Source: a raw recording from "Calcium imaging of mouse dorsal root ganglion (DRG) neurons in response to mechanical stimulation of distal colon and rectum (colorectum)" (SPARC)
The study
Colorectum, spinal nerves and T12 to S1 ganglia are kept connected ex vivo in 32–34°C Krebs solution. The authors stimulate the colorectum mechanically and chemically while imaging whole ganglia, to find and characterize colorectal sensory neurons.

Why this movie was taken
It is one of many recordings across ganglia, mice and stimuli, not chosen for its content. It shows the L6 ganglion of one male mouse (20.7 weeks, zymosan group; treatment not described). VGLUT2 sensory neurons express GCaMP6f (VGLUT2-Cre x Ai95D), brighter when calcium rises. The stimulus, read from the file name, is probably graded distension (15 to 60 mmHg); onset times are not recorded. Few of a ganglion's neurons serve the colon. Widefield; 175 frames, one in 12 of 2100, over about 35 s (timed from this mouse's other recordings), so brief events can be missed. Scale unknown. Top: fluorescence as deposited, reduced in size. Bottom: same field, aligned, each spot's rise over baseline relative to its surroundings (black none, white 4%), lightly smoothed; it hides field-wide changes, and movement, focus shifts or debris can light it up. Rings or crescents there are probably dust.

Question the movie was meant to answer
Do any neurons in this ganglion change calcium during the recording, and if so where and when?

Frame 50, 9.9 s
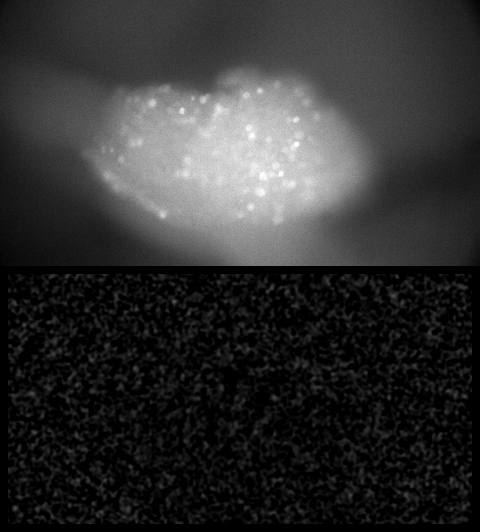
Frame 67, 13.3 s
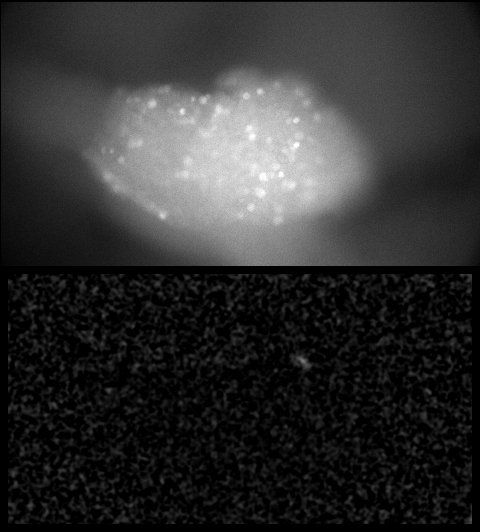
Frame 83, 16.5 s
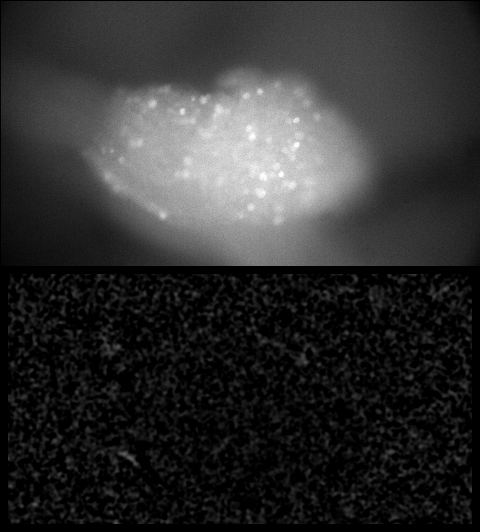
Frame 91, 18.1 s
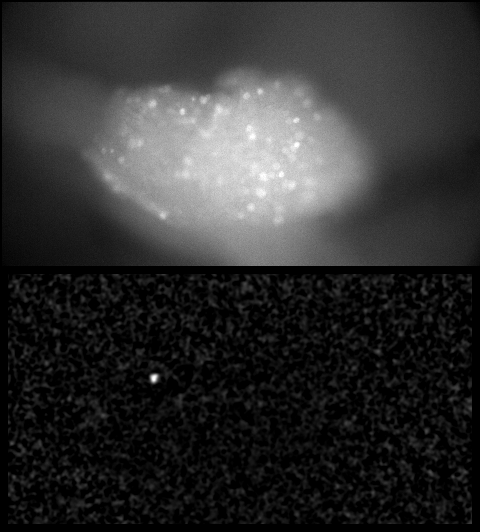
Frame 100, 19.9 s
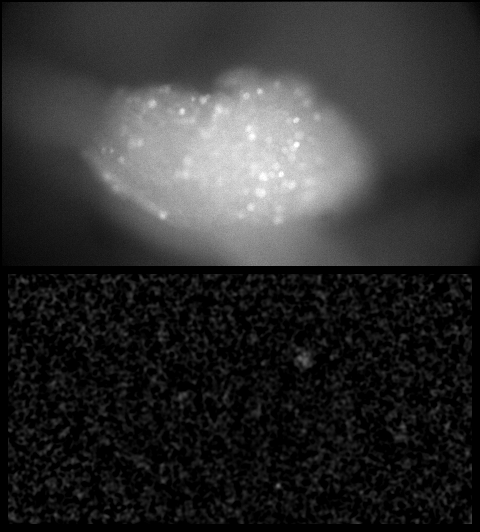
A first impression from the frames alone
One neuron gains calcium after all four ganglion displacements and holds it for most of each one. Frames: a soma-sized soft signal follows the shifts at about 5.0, 11.6, 18.1 and 24.5 s, holds with some sag, and fades after each return. It lags the shifts, and no similar rise follows the last return. Amplitude does not grow clearly although the displacement mostly does. Established: spikes invading the soma raise calcium, and slowly adapting stretch-sensitive afferents fire through a held distension. Inference: the displacements are distension steps and this is a low-threshold colorectal afferent already near its GCaMP ceiling at the first step. Pressure was not recorded.

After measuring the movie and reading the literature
Gut nerve cell responds to every distension step
One blurred sensory neuron brightens during each of four probable gut distensions (4 of 4) and dims between them; what is probably the same cell, sharp at another focal depth, does so again and also brightens during fluid flow, as a neuron class this laboratory has already described would.

Untested: pressure, stimulus times, colon labelling and moving the ganglion without distending the gut. The link to the gut is therefore inferred.

A blurred neuron near the upper edge of this L6 ganglion brightens in 4 of 4 tissue shifts, holds for about five seconds with some sag, and dims after each return. It is in the raw fluorescence: rises of 1.31, 1.26, 1.47 and 1.80%, with 0 of 142 control blobs reaching the cell's value at any step. There is no fifth rise.

Movement is the main suspect, and some measurements point to it. Two fixed-looking specks and three nearby blurred blobs also rise with the steps, and the cell follows the specks by only about 0.25 s at steps 2-4. At the first step's end the cell falls before them. Cell and specks correlate at 0.63. But those signals grow from step to step, while the cell changes only about 1.4-fold and is already strong at step 1, where no control exceeds 0.76. The step term survives regression on specks and measured shift (1.28 ± 0.09). I conclude that the rise is real, with some movement probably added at later steps.

The companion movies help most. At the other focal plane a sharp spot, a few pixels away, rises in 4 of 4 steps by 1.44, 2.86, 2.74 and 2.61, in a trial with a different movement history. During flow it rises 3.18 in that plane, above all 130 controls, and 1.64 in this plane, where only the two specks exceed it. Whether the sharp and blurred spots are one cell is likely but not proved: the blurred one carries 1.5 to 1.75 times more light than simple defocus predicts. In all, 3 of 5 movies opened show it, all from one ganglion; two other mice do not, on weak tests.

The best reading is a low-threshold colorectal afferent that also responds to flow, which the laboratory would call muscular-mucosal, unless flow raised the pressure. The idea that it is near its indicator ceiling from step 1 is not supported, since the sharp plane gives half the response at step 1. A plateau from step 2 remains possible.

The kind is known. PMC7991386, which I opened, uses 5-s steps of 15 to 60 mmHg and defines this class. PMC6513768, also opened, reports 18.4% muscular-mucosal and 34% low-threshold muscular neurons in L6 and distrusts calcium amplitude. What is left is one individual cell, seen in one animal.

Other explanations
1. Movement, focus or dust as the whole cause: about 8%. For: specks and three nearby blurred blobs follow the steps; lag at steps 2-4 is only 0.25 s; specks exceed the cell in Lyr2 shear; correlation 0.63 here and 0.76 there. Against: the cell is largest at step 1 of all 142 controls (next 0.76), nearly flat while the gauges grow, survives the regression, sags to near baseline around frames 85-90 of Lyr2 shear while the specks stay bright, and is compact and strong in Lyr1 shear. A movement contribution to later steps is likely.
2. Real calcium caused by traction on ganglion or root, not by the gut: about 15%. Not testable here. Against: it holds for seconds and through flow while measured displacement drifts.
3. Muscular low-threshold afferent, the shear response being pressure during flow: about 25-30%. The response is held for most of the flow, which fits pressure. Not testable.
4. Two neighbouring cells, one per plane: about 20%. For: a defocused image should conserve light, but amplitude x sigma squared is 107 in Lyr2_2d and 61 in Lyr1_2d (135 and 89 in shear), so the blurred spot holds about 1.5-1.75 times more, perhaps with a neighbour at (102,307). Trial differences or fit of the extended tail could also do it. The trace correlation of 0.74 does not separate one cell from two driven alike.
5. Lyr1 and Lyr2 as one trial: unlikely; the frame 122-131 disturbance is only in Lyr1, and two other spots correlate at only 0.31 and 0.14.

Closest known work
PMC7991386 (opened): same preparation, indicator, step protocol and response class. Left over: this individual cell, its two-plane view, and step 1 being half of steps 2-4 in one trial.
PMC6513768 (opened, nearest for class sizes): 791 lumbosacral colorectal afferents; L6 has 18.4% muscular-mucosal and 34% LT-muscular; Figure 3B,C captions describe the same step and flow tests; warns that calcium magnitude is unreliable across neurons. Different mice and microscope.
PMC3791392 (search listing only, not opened): stretch-activated firing recorded at mouse colon endings.

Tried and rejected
Phase correlation and gradient-based alignment both flip by about 0.5 px between frames, possibly from video compression, so displacement timing was taken from two fixed-looking specks; their identity as dust is assumed. A whole-field difference measure drifts and was not used for lag. My first speck measure (0.20, 0.71, 1.49, 2.33, against the start of the movie) overstated the speck growth; measured against adjacent gaps it is about 4- to 6-fold. My earlier wording that neighbours stay silent is withdrawn: three rise. Matched filter in other mice: 0.68 (L5) and 0.45 (L6) against 0.92 here. A search of the 20200917 movie without assumed step times found only spots that share one long period from frame 106, as a shift of the tissue would give. One script failed and was rerun as a check.
Could processing have made it? The processed bottom panel alone could (baseline, surround subtraction, smoothing), so all numbers except the a check matched filter and the a check search of the 20200917 movie are from the deposited top panel. My alignment and surround subtraction can leave movement residue, measured by the blobs and specks above. Keeping one frame in 12 hides single spikes and limits timing to 0.2 s, but cannot create holds of about five seconds.

